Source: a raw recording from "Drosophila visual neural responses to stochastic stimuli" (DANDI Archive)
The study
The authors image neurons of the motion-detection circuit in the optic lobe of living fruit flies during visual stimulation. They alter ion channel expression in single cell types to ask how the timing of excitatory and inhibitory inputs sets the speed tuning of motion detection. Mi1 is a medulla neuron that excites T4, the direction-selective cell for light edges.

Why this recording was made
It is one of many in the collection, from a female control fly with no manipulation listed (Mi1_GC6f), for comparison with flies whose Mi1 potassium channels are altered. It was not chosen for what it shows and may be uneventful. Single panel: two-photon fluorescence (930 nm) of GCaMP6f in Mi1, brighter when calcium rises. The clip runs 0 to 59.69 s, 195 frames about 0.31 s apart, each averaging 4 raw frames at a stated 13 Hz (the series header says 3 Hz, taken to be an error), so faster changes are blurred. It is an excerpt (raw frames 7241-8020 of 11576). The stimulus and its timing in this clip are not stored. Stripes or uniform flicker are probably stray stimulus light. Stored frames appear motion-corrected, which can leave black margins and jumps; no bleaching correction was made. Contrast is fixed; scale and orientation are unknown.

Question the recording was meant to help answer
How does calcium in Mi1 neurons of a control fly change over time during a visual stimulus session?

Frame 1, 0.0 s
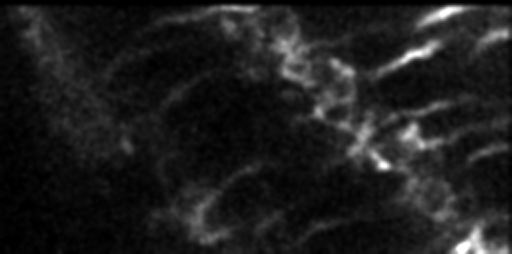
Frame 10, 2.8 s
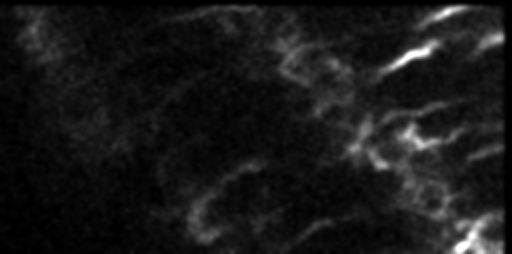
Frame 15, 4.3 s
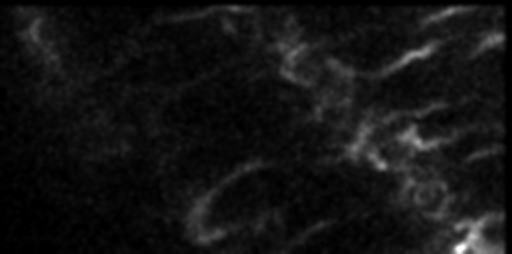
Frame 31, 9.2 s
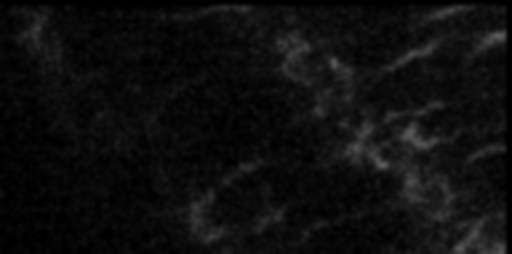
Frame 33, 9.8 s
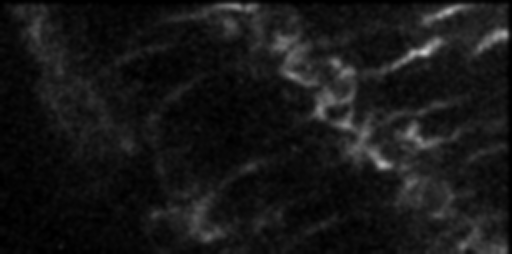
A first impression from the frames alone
The far-end cluster seems to join alternate cycles promptly, as if the drive has a hidden 20 s structure. Seen: the cluster is bright at 0.0 s, lags at 9.8 s (doubling only by 10.5-10.8 s), rises with the array at 19.7-20.0 s, falls as the array rises at 29.8-30.5 s, jumps nearly fourfold with the array at 40.0 s, lags at 49.8 s and does not gain at 59.7 s. The sequence is prompt, late, prompt, absent, prompt, late, absent. Inference: two stimulus conditions may alternate, or the cluster's column may carry over adaptation or inhibition from one cycle to the next. Only seven onsets are visible and the first is not seen from its start, so chance alternation is possible.

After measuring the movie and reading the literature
Patch's start times do not prove 20-second alternation
One patch of Mi1 branches in the fly's visual system starts earlier or later than the rest from one shared 10-second event to the next, but five usable events cannot show a 20-second alternation, and whole cycles of the patch do not alternate.

The deciding test, odd against even cycles over the whole recording with the stimulus log, could not be run. In this 60 s excerpt only 5 of the 7 named onsets can be measured, so no ordering of them can give a chance value below 1 in 10.

Mi1 neurons tile the medulla, one per column, and respond to brightening at one place in visual space. In this control fly most of the field brightens together about every 10 s (autocorrelation 0.74). A bright cluster at one corner does not keep step with it. It is late at 9.8 s by about 0.8 s, leads at 19.7 s by about 0.5 s, rises promptly at 40.0 s and lags one frame at 49.8 s. At 29.8 s it is falling from a brightening of its own that began at 27.1 s while other branches light up, and it rises about half a second after the rings' delayed main rise. That weak start is shared: all 10 of 10 regions are weakest at this onset.

So the even-numbered onsets do lag more than the odd ones, 3 of 3 against 2 of 2. Two of nine other regions, probably one neighbouring column, share that sign. I report this against my reading. My first idea, that averaging four raw frames produced part of it, fails: a simulation gives differences of at most 0.03 s. The excerpting does matter, because it leaves so few onsets.

The rest speaks against a strong 20 s structure. Whole cycles of the cluster do not alternate (p 0.70 and 0.90), it has no positive correlation at 20 s (-0.10), and the 'late' cycle 6 closely matches cycles 1 and 5. None of five other movies shows a reliable whole-cycle alternation, although one correlates better at 20 s than 10 s. The test is blunt: it misses weak injected alternation.

What is seen is a shared drive plus rises the rest of the field does not share. In the late part of the cycle these occur in 5 of 10 regions, all toward the lower right, and four times in the cluster; the other five have none. Where one falls just before a shared onset, at 27 s for the cluster, it changes how that onset looks. I infer a chance ordering (about 0.70). What causes the private rises is untested: local stimulus content is plausible because Mi1 has a local receptive field, and retinal movement is another possibility. Suppression carried over from earlier activity has little support.

The nearest paper opened, PMC13211874, shows Mi1 calcium responses to flashes and noise bars without such alternation in the passages read. The source paper could not be opened. Nothing new is established.

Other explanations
1. Two stimulus conditions alternating (about 0.12). For: the latency order (3 of 3 even later than 2 of 2 odd) and the same sign in ring420 and ax460. Against: whole-cycle tests; only 2% of tiles in this movie correlate better at 20 s than 10 s; 7 of 9 other regions show no such order. A condition seen only in the lower right is not excluded.

2. Carry-over, i.e. suppression after private activity (about 0.08). For: cluster falls at 29.8 s after its plateau; ax460 falls near 19.7 s after its 19.1 s event. Against: all 10 of 10 regions are weakest at 29.8 s, so the weak onset is not special to the cluster; ax460's level after 19.7 s (0.50) is not its lowest (0.42, 0.46 at later onsets); node, blob410 and ring420 are active before 49.8 s and then reach their highest level; no overall relation, r 0.08, p 0.66.

3. Sampling artefact: rejected (under 0.03). I first blamed the 32.5-frame cycle. A simulation with constant true lag and 4-frame averaging gives lags that vary at most 0.03 s between onsets, too little for the 0.14-0.16 s contrast at 40.0 and 49.8 s.

4. Movement or focus (about 0.05): in-plane shifts at most 3.2 px; cluster against image sharpness with the field removed, r 0.11. Axial movement at the image edge is not excluded.

5. Retinal saccades shifting receptive fields (PMC10103069): a possible source of private rises, compatible with the main account; untested.

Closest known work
Nearest, PMC13211874 (opened in passages): Mi1 GCaMP6f two-photon responses to full-field flashes show a transient then a plateau, which C2 feedback reduces and sharpens; receptive fields come from 5-degree ternary noise bars. Same: cell, indicator, dependence on receptive-field position. Differs: no cycle-to-cycle alternation in the passages read. Left as new: nothing established.

PMC8891015 (opened in passages): Mi1 voltage follows luminance in a local receptive field under white noise. Differs: voltage; no cycle-to-cycle latency in the passages read.

PMC10103069 (opened in passages): spontaneous retinal saccades activate visual neurons, and retinal movement shifts receptive fields. Differs: HS, VS and LC14 cells, not Mi1.

PMC8371135 (opened in passages): Tm9 and Tm4 responses to flashes and local bars; not Mi1 recordings in the passages read.

PMC11450186, PMC8967382 (not opened): luminance gain control; leads only.

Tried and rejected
- Full-recording odd/even test and stimulus log: not available; only 780 raw frames.
- Whole-cycle permutation: no alternation. Control: synthetic delays of 1-3 s and a 2 SD injection reach the floor p 0.1; 0.25, 0.5 and 1 SD are missed (p 0.8, 0.6, 0.3).
- Automatic half-rise: misreads the plateau at 29.8 s, so frame values and level crossings were used too.
- Sampling-phase explanation: my own earlier claim, refuted by simulation.
- Carry-over: no relation; weak onset at 29.8 s is field-wide.
- In-plane motion as the cause: rejected. Sharpness: r 0.11.
- Earlier wording that each column has private events: narrowed, since 5 of 10 regions have none in the late phase.
- PMC7003801, recalled from memory: not in the open collection, not used.

